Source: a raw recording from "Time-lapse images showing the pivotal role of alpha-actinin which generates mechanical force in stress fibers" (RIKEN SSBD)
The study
The authors reduce the actin crosslinker alpha-actinin in mouse C2C12 myoblasts with an shRNA against all four isoforms (a knockdown, not a knockout) and compare them with cells expressing a non-targeting shRNA. The collection has confocal time-lapse of myosin IIA and actin in stress fibers, FRAP of GFP-actin, and migration movies.

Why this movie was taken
It is one of several 4-hour single-cell migration recordings, made so that knockdown and control cells can be compared on fibronectin-coated glass or soft gel. Here knockdown cells were seeded sparsely on a 2.3 kPa fibronectin-coated polyacrylamide gel and grown overnight. Grey is phase contrast (Nikon BioStation IM, 37 °C, 5% CO2), with no fluorescence. Single panel; 25 frames, 10 min apart, 0 to 240 min; 0.441 µm per pixel, field 353 x 265 µm. No stimulus or drug is recorded. Seven focal planes 2 µm apart were taken; only the sharpest overall is shown. Contrast is fixed, so bright halos can clip; drift and background are uncorrected. Whole-field brightness changes are probably instrumental, and stationary blurred rings probably out-of-focus material or optics (both inferred).

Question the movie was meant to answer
How do the shape and position of an alpha-actinin knockdown myoblast on a soft substrate behave over 4 hours?

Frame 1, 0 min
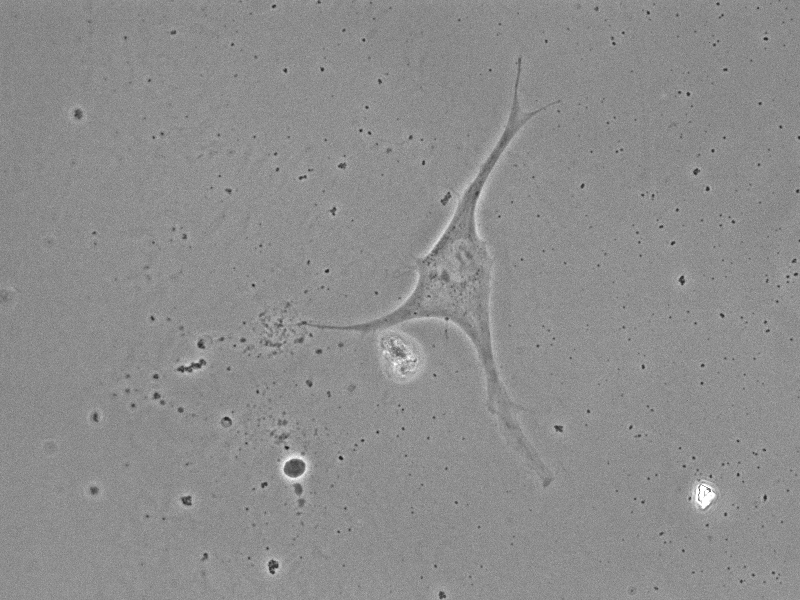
This is a single C2C12 myoblast, a muscle precursor that crawls by pushing out actin-rich protrusions, gripping fibronectin through integrins, and pulling with myosin II. Alpha-actinin crosslinks actin filaments in stress fibers and near adhesions, so it helps contractile force build up and reach the substrate. With all four isoforms reduced but not absent, and a 2.3 kPa gel that resists pulling far less than glass, the recording tests whether the cell can still coordinate protrusion, traction and rear release into net movement.

The cell is spread and anchored in three directions, with no single front yet evident. Three long arms leave a body that holds the nucleus, with its dark nucleoli, among granular organelles; the two longest arms span roughly 190 µm tip to tip. The smooth, inward-curved edges between arms suggest that cortical tension is pulling against anchored tips, so some contractility probably remains. One arm forks into two fine points, another tapers to a thread and could be a retracting tail, and the third is flatter, with faint side extensions that may be thin lamella. One frame cannot tell growing arms from retracting ones. The rounded granular body beside the thin arm is probably a dead cell or debris.

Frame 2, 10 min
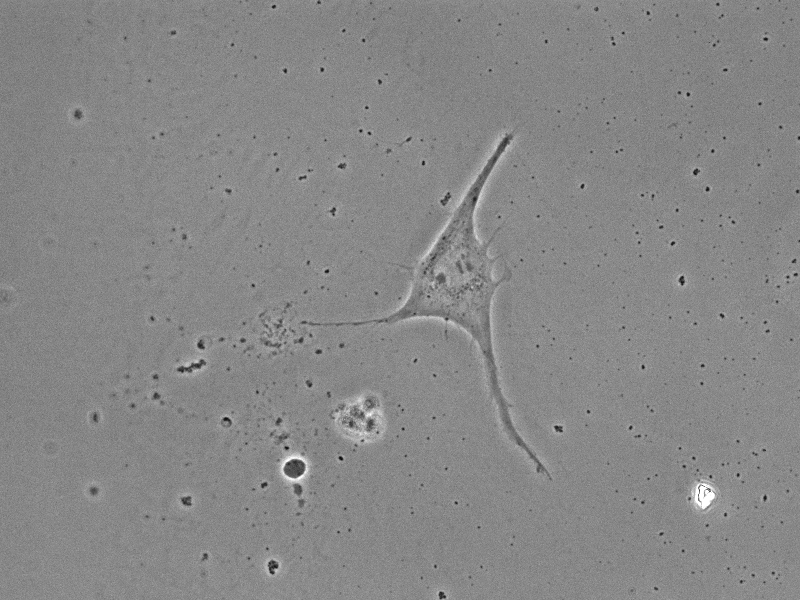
The myoblast has lost its hold at the forked arm while keeping its other two anchors. That tip pulled in by roughly 35 µm and both fine points disappeared, leaving a blunter, denser end, as expected when adhesions release and cortical tension reels the arm in. This supports residual contractility, though elastic recoil could contribute, and one 10-minute step cannot separate them.

The thin arm's tip stays fixed while cytoplasm drains toward the body, drawing more of the arm into a thread, which fits a persistent adhesion. The flatter arm also holds its tip but loses its faint side extensions and narrows.

Meanwhile, the cell puts out a small looped lamella and fine spikes from the flank beside the nucleus, between the two longest arms, probably from new actin assembly. The nucleus barely shifts, so this is reshaping without clear migration yet. The rounded granular body moved about 30 µm and became lobed, so it is loosely attached; a dying cell remains likely.

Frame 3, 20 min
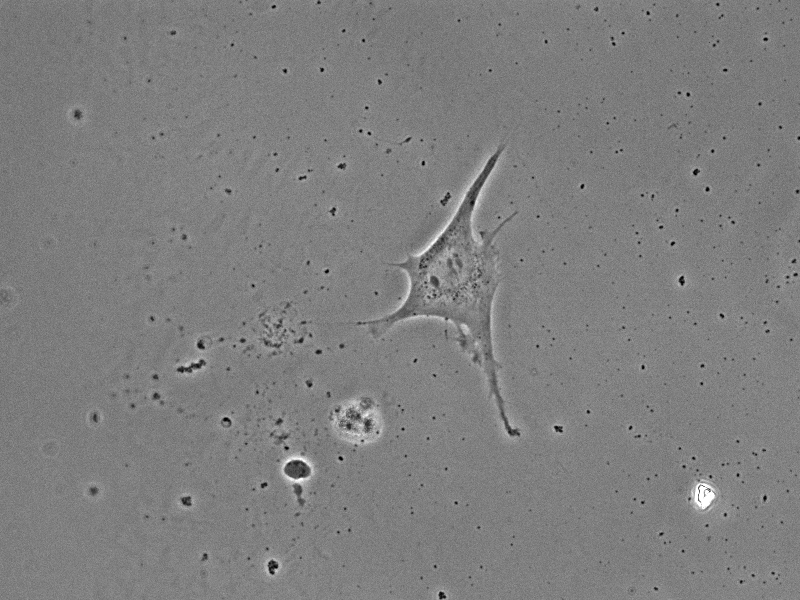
The myoblast is drawing in its arms while protruding at several places closer to the body, so it is reshaping without choosing a front. Its longest arm has shortened by about 26 µm to a dense, knobbed tip, as expected when distal adhesions fail and the arm reels in by contraction or recoil. The thin arm's cytoplasm has now withdrawn about 24 µm too, but a faint thread still runs to the old tip and is probably a retraction fibre stuck to fibronectin. That distal hold therefore seems to persist even after the arm empties. The remaining arm shortens only slightly.

New actin assembly probably drives the opposite changes: the looped lamella has filled into a flat sheet beside a lengthening spike, a spike on the opposite flank has broadened into a pointed protrusion, and ruffled lamella has appeared at the bases of both retracting arms. The nucleus shifts only about 3 µm. Scattered protrusion might reflect weak alpha-actinin crosslinking or poor grip on soft gel; this cell alone cannot tell.

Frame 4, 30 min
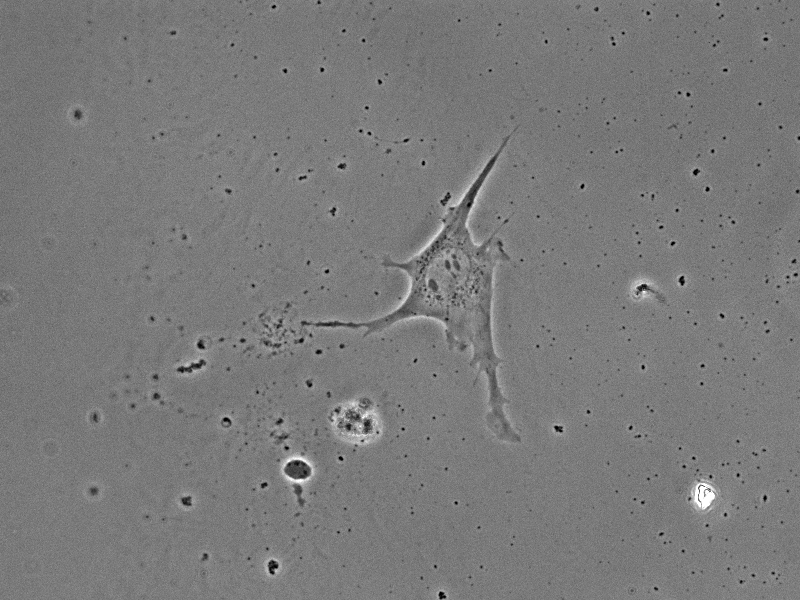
The myoblast has switched from withdrawing its arms to spreading them again. The longest arm's dense, knobbed tip has opened into a thin, flat lamella at almost the same place, which suggests that it regained grip and that new actin assembly now outpaces retraction. Cytoplasm has refilled about 24 µm of the faint thread beyond the thin arm. This supports a retraction fibre that stayed attached and probably served as a track for regrowth. The third arm has also lengthened by roughly 10 µm.

Nearer the body, the ruffles beside the longest arm have merged into a continuous sheet and the pointed flank protrusion has gained a broader tip. On the opposite flank the spike has thinned, while a dark, probably folded ruffle stands next to it. The nucleus barely moves: protrusions pulling in several directions probably balance one another, although limited traction could also keep the body in place.

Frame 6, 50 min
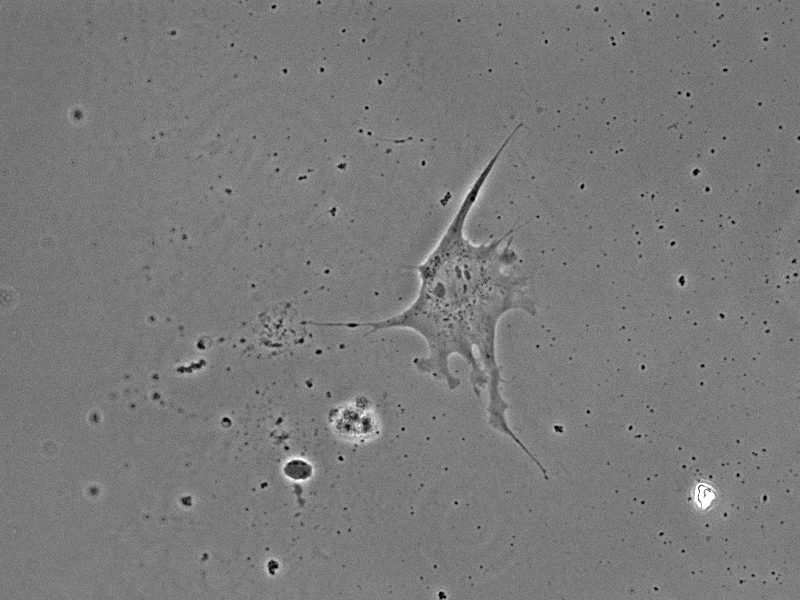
The myoblast is now biasing its protrusion toward one side, the flank between its two longest arms, while giving up ground opposite. That flank first sent out a scalloped, ruffling lamella, which by 50 min forms a broader sheet reaching roughly 18 µm beyond the old edge, probably driven by branched actin assembly. On the far side, the pointed protrusion has collapsed to a short fibre, and cytoplasm has again drained from the thin arm, leaving a beaded thread whose tip still holds. The refilling seen at 30 min was therefore transient regrowth.

The longest arm advances about 22 µm, mostly in the first 10 minutes, then its flat tip narrows to a thin process. The sheet near its base divides into lobes.

The nucleus shifts only about 4 µm toward the new lamella, mainly after that lamella spreads. This fits the first hint of polarisation, but the persistent anchors probably still hold the body back.

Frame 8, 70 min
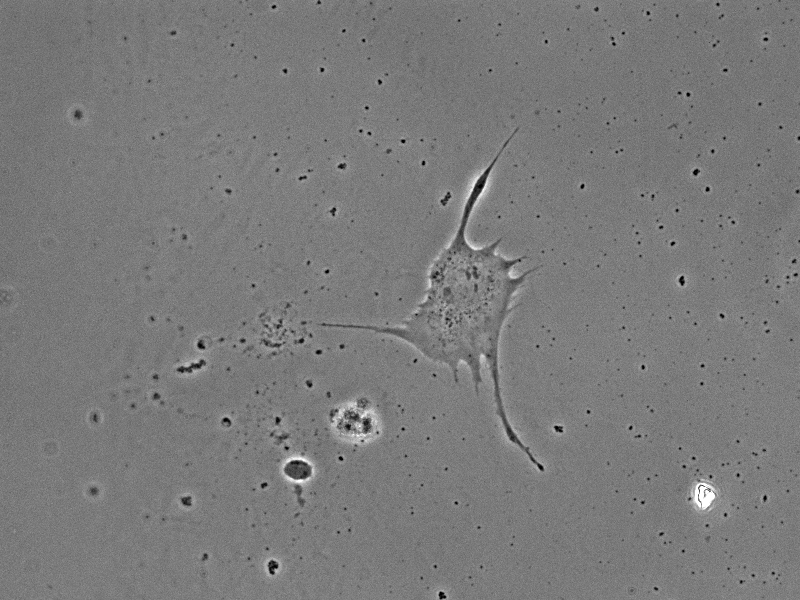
The myoblast has abandoned the one-sided protrusion that looked like emerging polarity at 50 min, so that bias was temporary. The lamella between the two longest arms folded into dense ruffles by 60 min, then drew back by 70 min to a few tapered spikes, probably held by small surviving adhesions. Ruffling before withdrawal suggests that the sheet gripped the fibronectin poorly, with contraction and rearward actin flow then outpacing assembly.

The cell is also tightening elsewhere. The longest arm narrows into a cord with a dense tip that recedes about 4 µm, and cytoplasm gathers in a swelling along the opposite arm. The lobes beside the longest arm shrink to spikes, while the margin toward the thin arm fills in smoothly. The thin arm shortens by about 8 µm and loses its beads, as expected if its distal hold partly slipped.

The nucleus advances only 3–4 µm toward the withdrawn lamella, and the opposite flank follows. The body therefore creeps even though no stable front persists.

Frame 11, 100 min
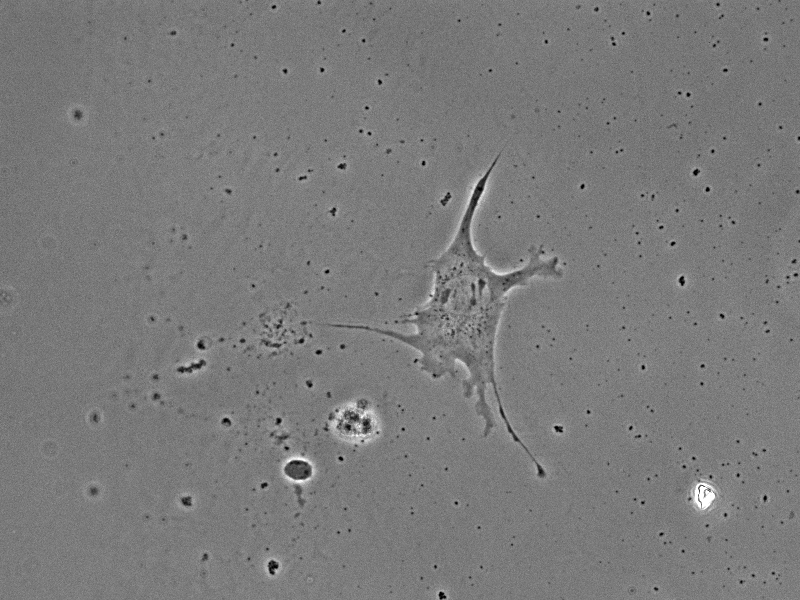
The myoblast has gone back to spreading, building new sheets where short spikes had stayed out after the last withdrawal. On the flank between its two longest arms the spikes shrank further by 80 min. One then grew about 20 µm in 20 minutes into a thick process with a ruffled, dividing end. The spikes between the thin and longest arms widened at their tips by 90 min, then merged into ragged lobes, one about 20 µm longer. This supports small adhesions surviving under the spikes and probably guiding new branched actin assembly.

The older arms pay for this: the arm opposite the longest one pulls in about 13 µm, mostly between 80 and 90 min, leaving a faint thread. The longest and thin arms lose cytoplasm but keep their tips.

The nucleus shifts about 4–5 µm toward the lobes, away from its earlier heading, and its nucleoli realign, probably through rotation, though a focus change could contribute. With two competing fronts, the earlier creep has not become directed migration.

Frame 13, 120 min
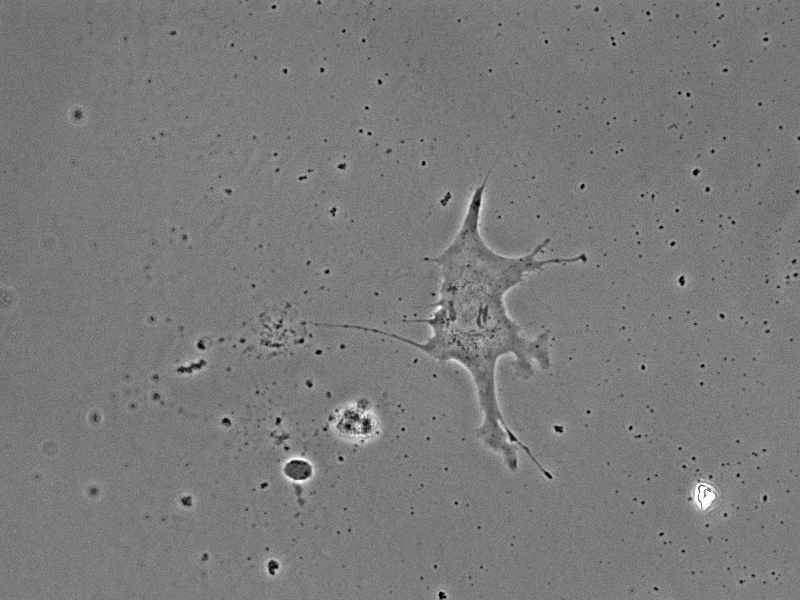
The myoblast now makes its clearest body movement so far. Its nucleus shifts about 10 µm toward the longest arm, split roughly evenly between the two 10-minute steps, and the granular organelles go with it. The opposite arm shortens by another 12 µm or so to a faint thread, so front extension and rear withdrawal are briefly aligned. Myosin II pulling against the distal adhesions probably moves the body, although recoil of the withdrawing arm could contribute.

The lobe beside the longest arm advances about 18 µm and spreads along that arm, while the lobes nearer the thin arm withdraw, leaving a smooth, curved edge. The older arm may guide the lobe, since its tip remains attached.

Competition persists, however. By 110 min the process on the flank between the two longest arms has lost its ruffles and become a thin, longer spike, and a new lobed lamella below it reaches about 20 µm. The thin arm also drains into a thread without losing its tip. One aligned episode is not yet sustained migration.

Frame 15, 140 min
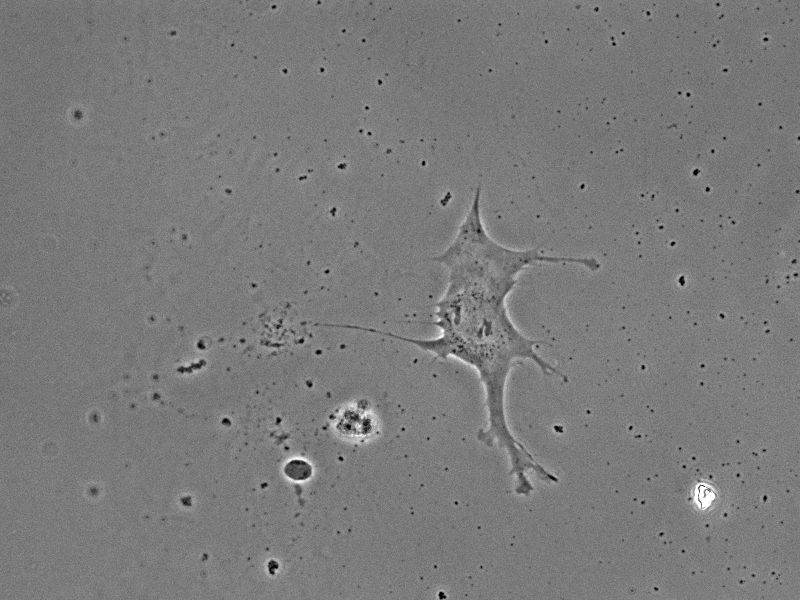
The myoblast's burst of body movement is fading, though its new front keeps advancing. The nucleus moves only about 3–4 µm further toward the longest arm, mostly in the first 10 minutes, and then its nucleoli tilt, which suggests a small rotation. The lobe beside that arm extends about 12 µm and by 140 min joins the old cord more broadly in a forked end, consistent with the arm guiding it.

At the opposite arm, the faint distal thread disappears by 130 min and the tip shifts sideways, probably because its outermost adhesion let go. The pointed tip then stays in the same place to 140 min, so a nearer adhesion probably still grips. That hold, together with the thin arm, may explain why this release brings no large forward jump.

The competing flank lamella collapses into a flared process, then a thin spike reaching about 10 µm beyond its old edge. Its adhesions probably survive while the sheet does not, repeating the cycle at 70 min. The older spike above loses its side branch but lengthens about 6 µm and regains a flared tip, so competition continues.

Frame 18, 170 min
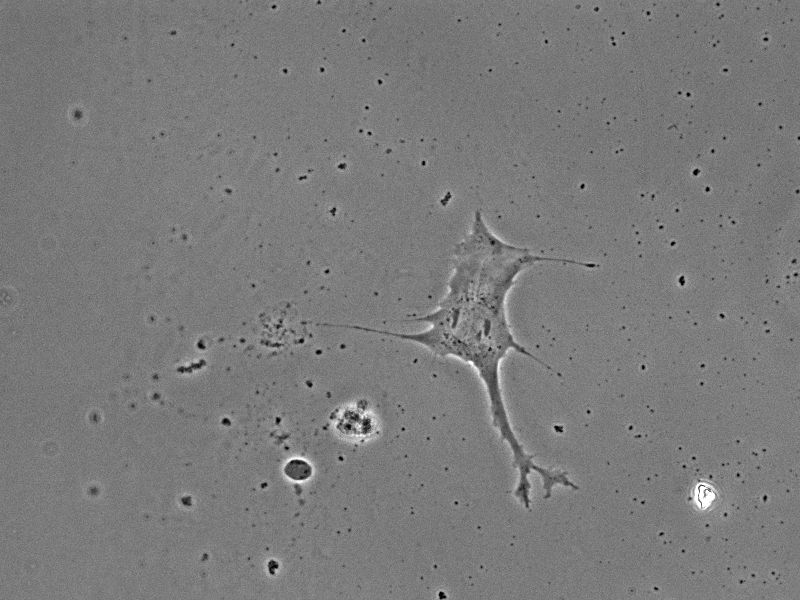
The myoblast keeps extending its front and withdrawing its rear, but its nucleus has nearly stalled, shifting less than about 2 µm. On the longest arm, the dense cord tip opens by 150 min into a ragged lamella, probably through renewed actin assembly. Both prongs of the fork then advance, ending about 6–10 µm further out while the shaft behind them narrows.

The opposite arm holds its tip until 150 min, then shortens by roughly 10 µm, mostly by 160 min, as expected if the adhesion that still gripped there failed.

Side competition weakens: the two processes between the longest arms thin toward largely fixed tips, and a small lamella beside the thin arm appears at 150 min but collapses by 160 min. Cytoplasm instead fills the base of a fine fibre parallel to the thin arm, probably reusing its attachment. Those persistent side anchors may restrain the nucleus. Faint lengthwise striations near it could be actin bundles or surface folds; phase contrast cannot distinguish them.

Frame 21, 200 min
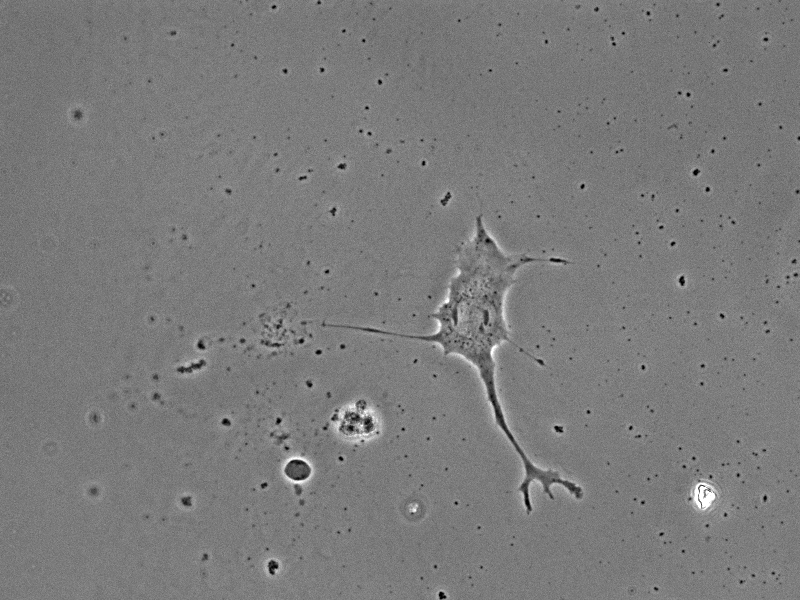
The myoblast is now giving up its side attachments, but its body is not moving forward. Both processes on the flank between the two longest arms draw in. The upper one shortens by about 14 µm and the lower by about 9 µm; their tips become dense knobs with traces of thread beyond. This fits failing adhesions and cytoplasm reeled back by contraction or recoil. The fibre parallel to the thin arm thins by 180 min and is withdrawn by 190 min, so its attachment gave no lasting protrusion.

The front holds but advances only about 2–3 µm, its fork keeping cytoplasm while the shaft behind narrows. The thin arm and the shortened rear arm stay anchored.

The nucleoli swing level and their midpoint slips about 2–3 µm toward the rear, suggesting nuclear rotation with a slight backward shift rather than advance. Weaker side anchors without an advance count against those flank processes as the main restraint; the thin and rear arms, or weak forward traction, are likelier. The faint striations have faded, though focus could contribute.

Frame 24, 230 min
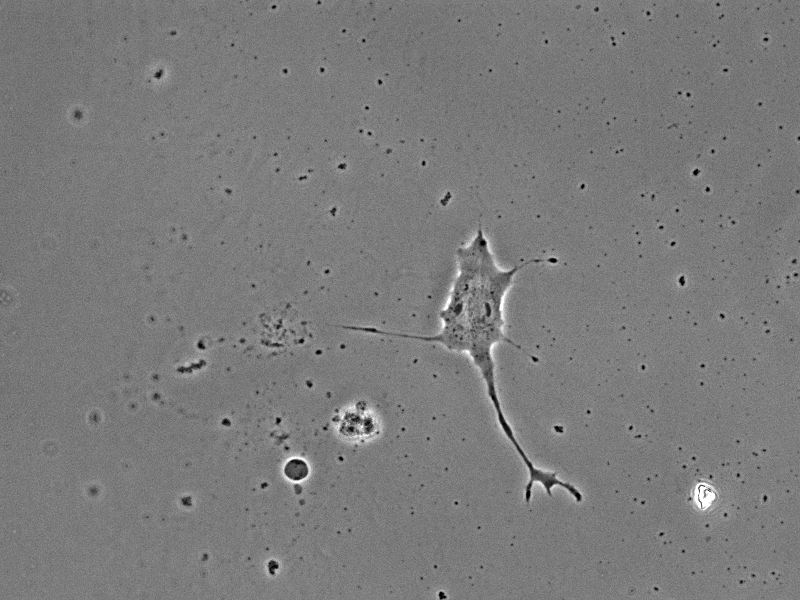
The myoblast is drawing in all round without travelling forward. Its body narrows by only about 1–3 µm across the nucleus but more behind it, and its flanks gain brighter phase halos, probably because the sides are becoming steeper and thicker. The thin arm pulls in by about 10 µm and the rear arm by about 6 µm. Both flank processes lose a further 4–5 µm, then largely stop as dense knobs on drawn-out threads, suggesting small adhesions still resist residual contraction.

The front has stopped advancing. One prong of its fork shortens by about 4 µm, another keeps its tip, and the shaft stays thin, so actin assembly there no longer exceeds withdrawal.

The nucleus shifts a further 3–4 µm back toward the rear, mostly by 210 min, and its nucleoli tilt before levelling again. With the thin and rear arms slipping yet no forward movement, my view of them as main restraints weakens, and poor front traction becomes likelier. Faint lengthwise striations reappear, still ambiguous between actin bundles and surface folds.

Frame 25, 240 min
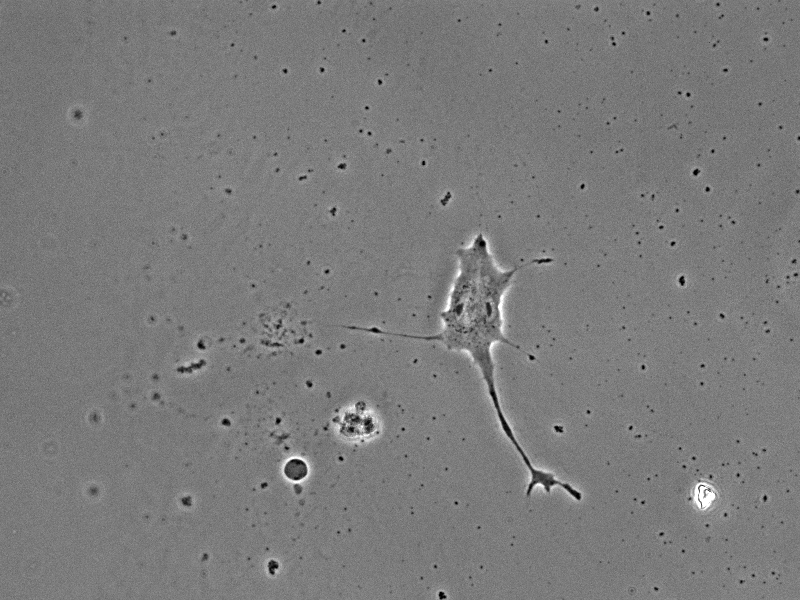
The myoblast ends the recording still drawing in its edges, more slowly and without moving its body. The rear tip withdraws by about 3 µm and one prong of the front fork by a similar amount, yet the nucleus stays put to within about 1 µm and the body no longer narrows clearly. The outermost front prong keeps its tip, so some grip on fibronectin remains there. The thin arm also holds its tip, while its cytoplasm gathers into a rounder swelling. The flank knobs slip by only about 2 µm, and the upper one stretches into a streak, probably as tension pulls on an adhesion that has not fully failed.

Over four hours this cell repeatedly built and lost protrusions but gained little ground, with its main body advance at 100–120 min. Weak front traction remains a plausible limit, but without forces or matched control cells, reduced alpha-actinin and the soft gel cannot be separated as causes.

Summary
A myoblast crawls when actin assembly extends its edge, integrins grip fibronectin, and myosin II pulls the body forward as rear adhesions let go. Alpha-actinin normally helps carry that pull through crosslinked actin; depleting it leaves stress-fibre myosin activity intact but lowers traction on the substrate (PMC11347286).

This knockdown cell kept protruding and withdrawing but rarely aligned the two. It began stretched between three arms and drew them in by 10–20 min. It regrew at 30 min, built a one-sided lamella by 50 min and lost it by 70 min, then spread competing lobes by 100 min. Its main advance came at 100–120 min, when the nucleus moved about 10 µm toward the longest arm as the opposite arm shortened. That arm forked and extended until about 170 min, while the nucleus stalled. From 180 min side processes failed, the nucleus slipped about 6 µm back, and by 230 min the body was narrowing, mainly behind the nucleus.

Smooth curved edges and inward-drawn arms suggest residual contractility, though elastic recoil may contribute.

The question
The movie answers descriptively for this cell, but not for knockdown myoblasts in general. The cell stays branched and keeps changing shape, going from about 190 µm tip to tip at 0 min to roughly 125 µm at 240 min. Its nucleus is about 25 µm from its start at 170 min and only about 20 µm at 240 min.

Frames at 0, 30, 100, 170 and 240 min show this: the rear tip withdraws by roughly 80 µm, whereas the front tip ends only about 15 µm beyond its original reach. The cell shortened more than it travelled.

Its small net movement is not a knockdown signature. A non-targeting control cell on the same gel went about 50 µm out by 120 min, turned back and ended about 23 µm from its start, while two knockdown cells in another recording ended roughly 55 and 100 µm away. Weak crosslinking has even been proposed to speed migration by destabilising adhesions (PMC11347286). With so few cells and no glass recordings or force measurements compared here, neither the knockdown nor the soft gel can be assigned as the cause.

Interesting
1. Retraction fibres and spikes may preserve attachment sites for regrowth. Cytoplasm refilled the thin arm's thread at 30 min, and spikes left at 70 min became lobes by 100 min. Confidence is moderate, because not every fibre gave lasting protrusion. Imaging paxillin and a membrane marker, then cutting fibres by laser, would test it.

2. The nucleus may rotate without travelling. Its nucleoli changed alignment by about 20–30 degrees around 100, 140 and 190 min, perhaps because uneven actin or microtubule forces twist it. Confidence is low to moderate, since focus changes could mimic this. Three-dimensional tracking of a chromatin marker, with LINC-complex disruption, would help.

3. The front may be mechanically poorly coupled to the body. Its outermost forked tip held at 170–240 min while the shaft thinned and the nucleus stalled or slipped back. Confidence is low, because weak tip traction or other anchors could do the same, and the control cell also turned back from a long forked arm. Traction-force microscopy with shaft cutting, in control and alpha-actinin-rescued cells, could separate these explanations.

